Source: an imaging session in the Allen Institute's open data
# A motor cortex neuron earns water faster by changing when it bursts

Before it had any task to do, one excitatory neuron in the motor cortex of a mouse was already bursting about six times a minute. Its activity was then made to pull a water spout towards the mouse's mouth. After a quiet start, and within a few minutes, the spout was arriving on almost every trial, usually in about two seconds. Yet the neuron's typical burst was about the size it had been at rest, and its average activity was barely higher. The bursts had moved to a new time, a quarter of a second after each trial began.

Two further things happened after the problem was solved. A nearby cell that had been silent began to burst along with the rewarded neuron. And the rewarded neuron kept delivering the spout at full speed while the mouse began to leave it waiting. These observations come from nine cells in one mouse during eleven minutes of task.

## The circuit and the task

The cells lay 125 micrometres deep in primary motor cortex, in upper layer 2/3, in a six-month-old female held head-fixed under a two-photon microscope. Excitatory neurons in this layer combine input from the thalamus and other cortical areas, excite one another, and drive the deeper cells that carry the cortex's output. Here they carried the calcium indicator GCaMP6m. Activity is given as ΔF/F, the fractional rise in fluorescence above a cell's quiet level, so that 1.0 is a doubling. A "burst" means a large calcium transient lasting about two seconds, which presumably reflects a train of spikes.

One cell, the conditioned neuron, controlled the spout. Each trial started with the spout withdrawing, followed 0.15 s later by a tone. Whenever the neuron's fluorescence exceeded a fixed threshold, close to its median at rest, the spout advanced, and the brighter the cell, the faster it came. If it arrived within ten seconds, a lick released water. After a reward, the neuron had to fall quiet before the next trial could start. Eight other cells in the same field of view, called neighbours here, had no influence on the spout. All nine were watched for 2.6 minutes at rest and then through 72 trials.

Other work shows that mice learn this task within tens of trials, and that the conditioned neuron, which is chosen partly for being active already, increases its activity more than most surrounding cells do (Daie et al., 2026, bioRxiv preprint). This mouse improved in the expected way. The spout arrived on 7 of the first 12 trials and on 59 of the remaining 60. The median time from tone to arrival fell from 9.4 s to 1.9 s, with misses counted as the slowest trials.

## The start of the trial captures the burst

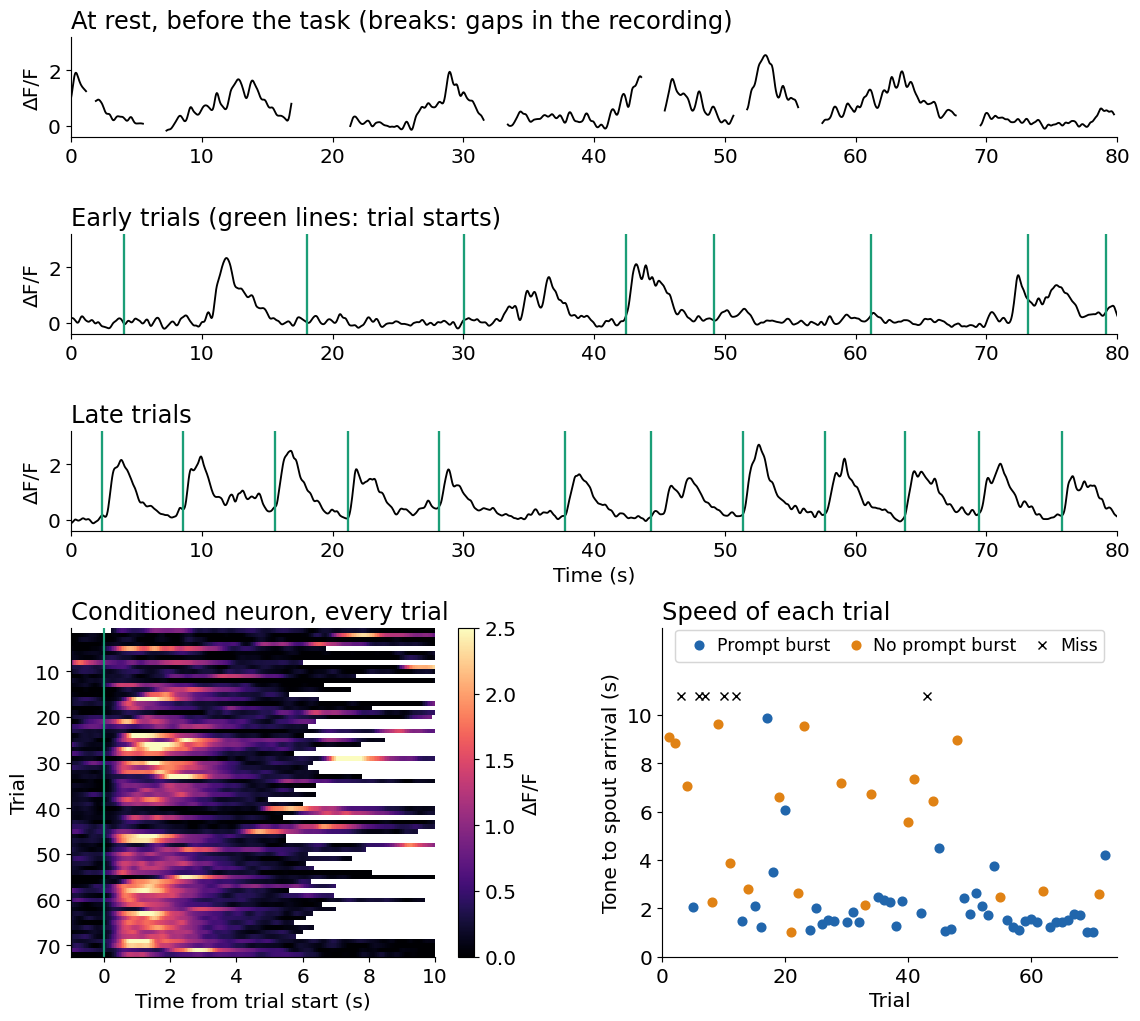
At first the conditioned neuron burst at scattered times, as the upper traces show. A prompt burst, meaning one that began within a second of the trial's start, occurred on only 1 of the first 12 trials. From trial 13, about two and a half minutes into the task, prompt bursts occurred on 44 of 60 trials. They form the bright column in the lower left panel, where white marks time belonging to the next trial.

These bursts were precisely timed. Their median onset was 0.26 s after the spout began to withdraw, and half began between 0.20 and 0.33 s. The timing tightened with practice: median onset was 0.30 s in trials 13 to 32 and 0.21 s in the last twenty, with most of the scatter gone after trial 32.

Because each trial waits for the neuron to fall quiet, a cell with its own six-second rhythm could look as though it were following the trials. That does not fit this cell. On nine trials the previous burst lay more than 8.5 s back, well outside the usual cycle, and five of these still brought a burst within half a second of the start.

The likely cause is an input set off by the start of the trial. In a different task, an auditory go cue is known to reach motor cortex through the midbrain and thalamus and to switch it rapidly into a movement-related state (Inagaki et al., 2022, Cell). A similar route could be at work here. The trigger might be the tone, or the sound and touch of the retreating spout. The two came too close together to be told apart.

## The bursts changed their timing far more than their size

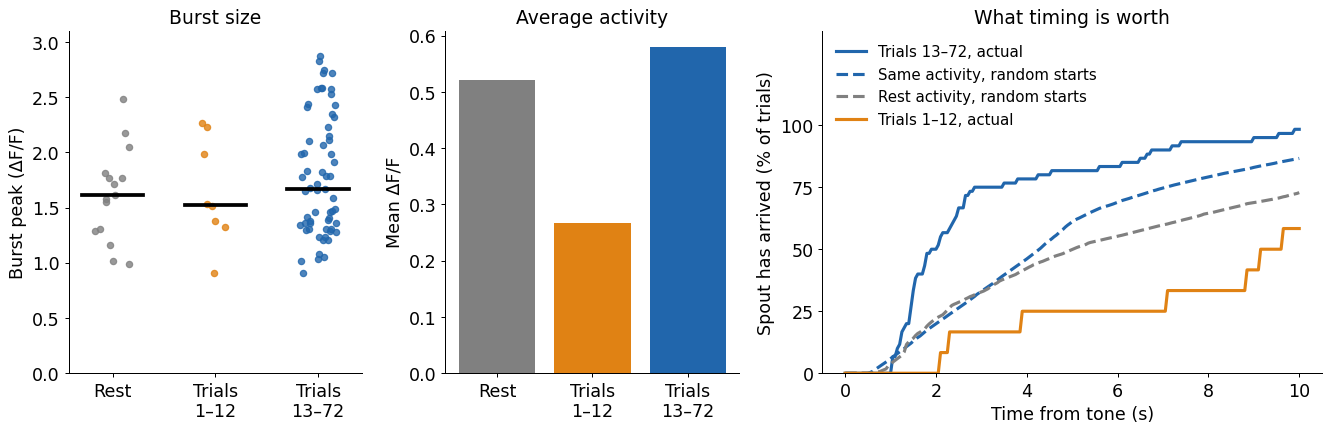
The conditioned neuron's median burst peaked at 1.61 ΔF/F at rest, 1.52 in the first 12 trials and 1.67 afterwards. The difference between rest and skilled performance was well within chance (15 and 62 bursts, p = 0.33), although the very largest bursts did occur during the task. Median burst width at half height was 1.8 s at rest and 1.9 s in skilled trials.

Average activity took a less obvious course. It was 0.52 at rest, dropped to 0.27 in the first 12 trials, and then rose to 0.58. Bursts came 5.7, 3.3 and 7.5 times a minute in the same three periods. Measured from the beginning of the task, the neuron doubled its activity. Measured from rest, it gained about a tenth, a rough figure because the resting record was short and had gaps. If that record was typical of the cell, most of the increase was recovery from an early lull, whose cause is unknown.

The value of timing can be measured, because the rule linking cell to spout is fixed. Applied to the recorded activity, that rule reproduces the outcome of 70 of the 72 trials, and arrival times to about 0.1 s. In the real trials from 13 onwards, the spout arrived within three seconds 75% of the time. The same activity, with trials started at random moments, would have managed this only 32% of the time (p about 0.001). Resting activity would also have managed it 32% of the time. The neuron's advantage in fast deliveries came mainly from its alignment with the trial.

Avoiding misses depended more on the amount of activity. With random starts, the activity of the first 12 trials would have met the ten-second limit 42% of the time, and that of the later trials 87%. Even resting activity would have met it 73% of the time, no worse than the mouse did at the outset. More frequent bursts thus removed most of the misses, and better timing made the successes fast.

The simplest reading is that the circuit attached a pattern it could already produce to a new trigger. Something similar, called reassociation, has been described in monkeys learning a brain-computer interface (Golub et al., 2018, Nature Neuroscience). The present session cannot show that reward caused the change. Growing alertness, or the return of a strategy from an earlier day, could look the same. The equipment also changed: the spout lagged the neuron by 0.7 to 1.2 s on the first five trials, and typically by less than 0.1 s from the seventh. Faster feedback may have helped, although three of the five early misses came after the lag had gone.

## When the burst fails, the start signal still reaches the cortex

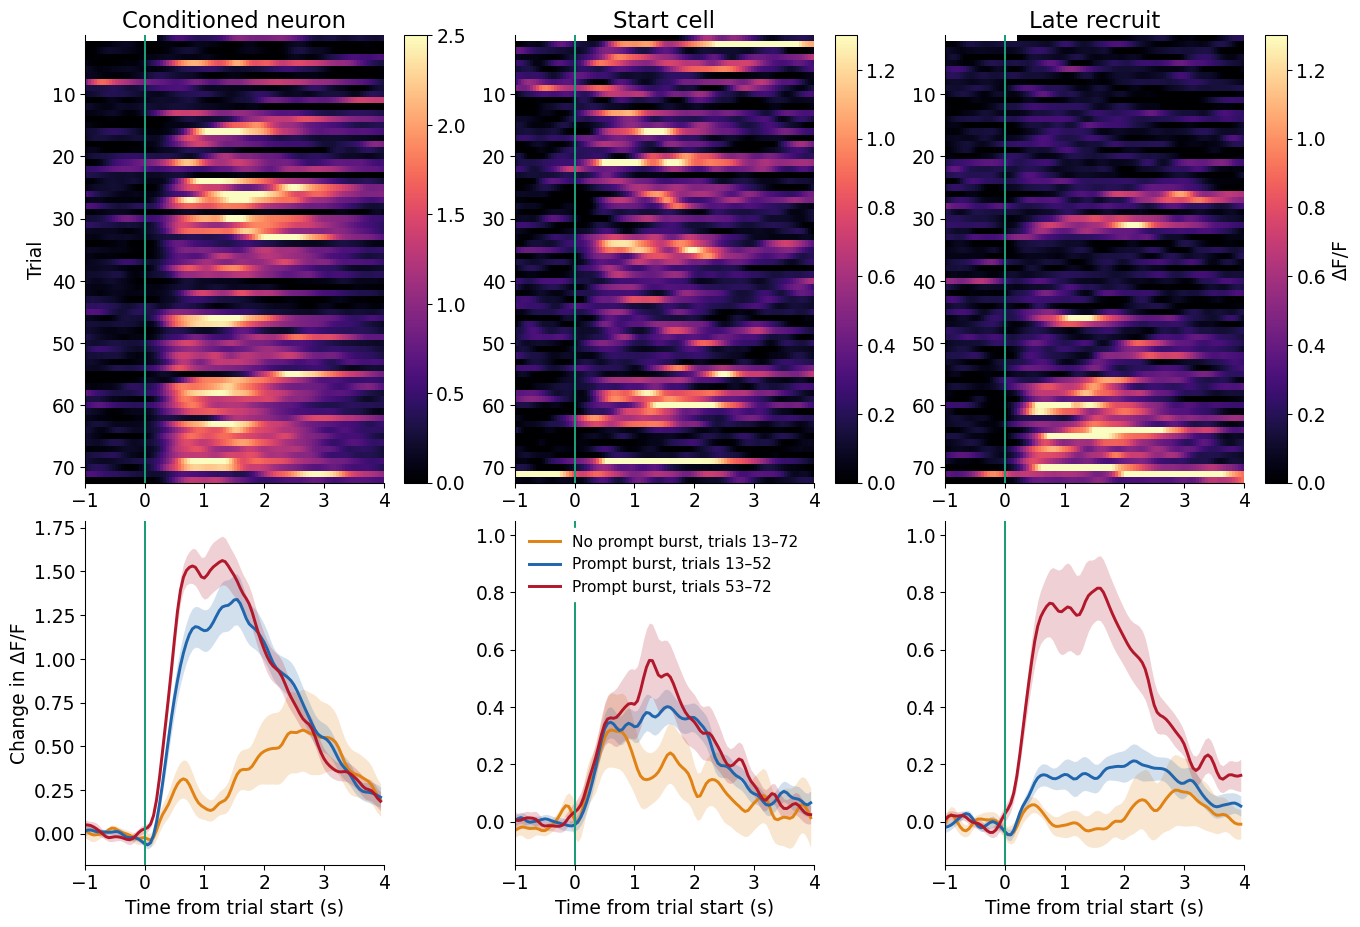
Even after trial 12, the conditioned neuron failed to burst promptly on 16 trials. These were costly: the spout took a median of 6.0 s to arrive, against 1.6 s with a prompt burst. On six of them the burst was only a little late, and on one the cell was already active. The other nine were outright failures, in which the neuron waited 4.5 to 8.3 s before bursting or, once, never burst.

One neighbour, the start cell in the figure, shows that the trial's beginning had still been registered. In the first 0.6 s its activity rose by 0.23 when the conditioned neuron burst promptly and by 0.21 when it did not. It rose by 0.19 even on the nine outright failures. A second neighbour showed a weaker version of the pattern, at 0.12 with a prompt burst and 0.14 without. Over the same interval the conditioned neuron's rise fell from 0.57 to 0.16. Its orange curve shows only a small bump before the delayed bursts begin. The neighbours as a group also responded weakly to the start in the earliest trials, by 0.06, before the burst had been captured.

The failure was not confined to one cell, however. Over the first second and a half, the neighbours' average rise was 0.18 with a prompt burst and only 0.07 without one (p = 0.006).

This suggests two stages. A brief start signal reaches the area whether or not the trial goes well. On most trials it then grows into a larger, longer event shared by the conditioned neuron and some of its neighbours. One guess is that local recurrent excitation supplies this second stage. Another is that it accompanies a movement that the mouse makes on some trials and omits on others. Daie and colleagues found that connections within layer 2/3 change with learning in this task, which makes the first idea plausible, but no connections could be measured here.

## A silent neighbour joins after the problem is solved

The largest late change belonged to a cell that earned nothing. This late recruit, on the right of the same figure, produced no large transients at rest or in the first 25 trials. It produced 3 in trials 26 to 32, 5 in the next twenty trials and 14 in the last twenty.

On trials with a prompt burst, its response in the first second and a half grew from 0.14 in trials 13 to 52 to 0.67 in trials 53 to 72, nearly fivefold (p < 0.001). The conditioned neuron's response grew by less than a third, from 1.00 to 1.29, and the start cell's did not change reliably. The recruit's correlation with the conditioned neuron, apart from the background they shared, climbed from 0.01 at rest to 0.21 in the early trials, 0.44 in the middle and 0.69 at the end. By then the two cells rose almost together, reaching half height at 0.35 and 0.41 s after the start.

Stray light from the conditioned neuron cannot explain this, because full-sized bursts earlier in the session left the recruit nearly untouched. The brain shifted by a few micrometres during the session, but the recruit responded across the range of focal depths seen in the late trials. Allowing for brain position, shared background and the conditioned neuron's own growth, an increase of 0.32 remained (p = 0.004). A second neighbour doubled its response, but that increase did not survive the same allowances. One neighbour in eight is thus a convincing recruit.

This need not conflict with the sparse changes reported by Daie and colleagues, whose trial-by-trial results cover the first 40 trials. Most of this cell's growth came later. It shows that the group of active cells can go on changing when the success rate has no room to improve. The recruit may have been receiving input below its firing threshold all along, until repetition strengthened that input. A change in the mouse's posture or effort is at least as plausible. The recruit responded most on trials when the mouse licked least and the brain sat slightly to one side (rank correlations of about 0.65 with each).

## Two neighbours peak late, and none is visibly suppressed

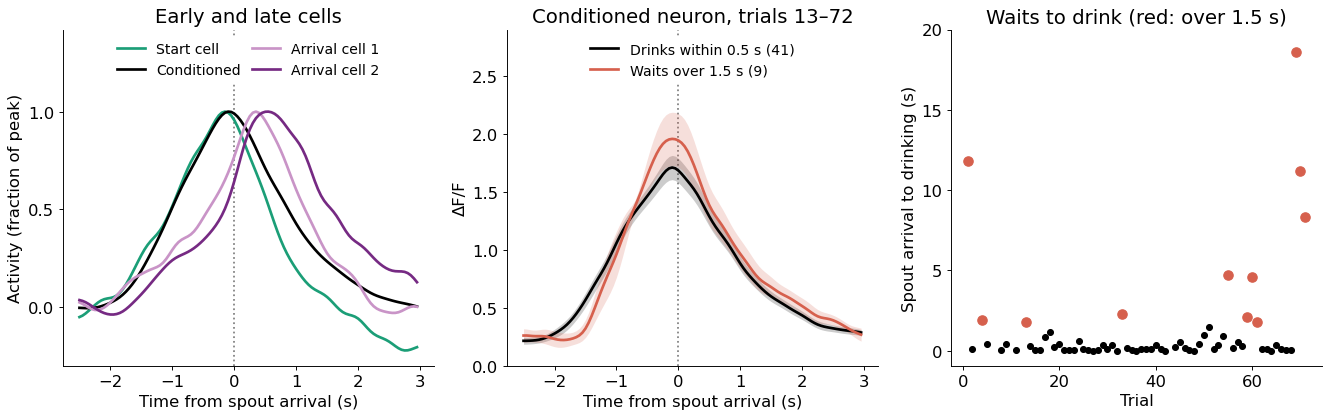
All eight neighbours brightened on average at the start of the trial, by 0.03 to 0.29, compared with 0.74 for the conditioned neuron. The smallest rises may be only the glow of surrounding axons and dendrites. With the two least responsive cells taken as a measure of that background, five of the other six still responded. No cell's average fell appreciably below its pre-trial level in the first three seconds. There was no sign that the conditioned neuron succeeded by silencing its neighbours, although modest inhibition of quiet cells would be hard to see with calcium.

The cells did differ in timing, as the left panel shows. The start cell and the conditioned neuron peaked together, about 0.1 s before the spout arrived. Two other neighbours, the arrival cells, peaked 0.35 and 0.55 s after it, both reliably later than the conditioned neuron.

The conditioned neuron's timing is partly built into the task, since its activity brings the spout. What drives the later cells is less clear. When the mouse drank at once, each rose by about 0.2 across the moment of arrival. Neither rose reliably at the nine arrivals after trial 12 that the mouse left waiting, nor when it finally drank. They may accompany the quick switch from bringing the spout to licking it, but nine trials are too few to settle this. The later of the two needs caution: brain displacement could account for 35% of its variation, against 11% for the conditioned neuron.

## The burst persists as the mouse grows slow to drink

The mouse usually licked within a fraction of a second of the spout's arrival. Towards the end it hesitated more often. It waited more than 1.5 s on 7 of the last 19 rewarded trials, compared with 4 of the preceding 46 (p = 0.01), which included a 12 s wait on the very first trial. These waits are red in the right panel. Drinking also became less vigorous, falling from about 15 licks in the two seconds after a reward to 9.

The conditioned neuron showed no matching decline, bursting promptly on 17 of the last 20 trials. On the last three rewarded trials its bursts peaked at 2.7, 2.2 and 2.4, all well above its median, and brought the spout in 1.0, 1.0 and 2.6 s. The mouse then left the spout untouched for 19, 11 and 8 s. On the final trial a weaker burst took 4.2 s, and the mouse touched the approaching spout but never collected the water.

These pauses separate the burst from its reward. As the middle panel shows for trials 13 onwards, the burst rose and fell in the same way whether or not the mouse drank. Between 1 and 1.5 s after arrival, activity had fallen to 0.73 on the 41 trials with immediate drinking and to 0.80 on the nine with a wait. On the six rewarded trials in the session with waits longer than four seconds, the eventual lick and water came with a fresh burst only once. The burst therefore needs neither licking at the spout nor water to begin, and it does not need water to end.

A tempting guess is that the mouse was becoming sated, while the link from trial start to burst had become automatic enough to run regardless. The evidence for that is thin. Thirst was not measured, the mouse drank promptly again for seven trials between its two late spells of waiting, and a lick that missed the spout would have gone unrecorded.

## What this session adds

In this small piece of motor cortex, a spontaneous burst became a cued one in a few minutes, with little change in its size. Its timing then sharpened, another cell joined it, and it persisted when the mouse was slow to drink. Where the new link was made remains open. The mouse was not filmed, so the burst may be part of the command for a movement of the paw, face or body. The nine cells were also chosen by the experimenter, and their proportions should not be taken as those of the layer.

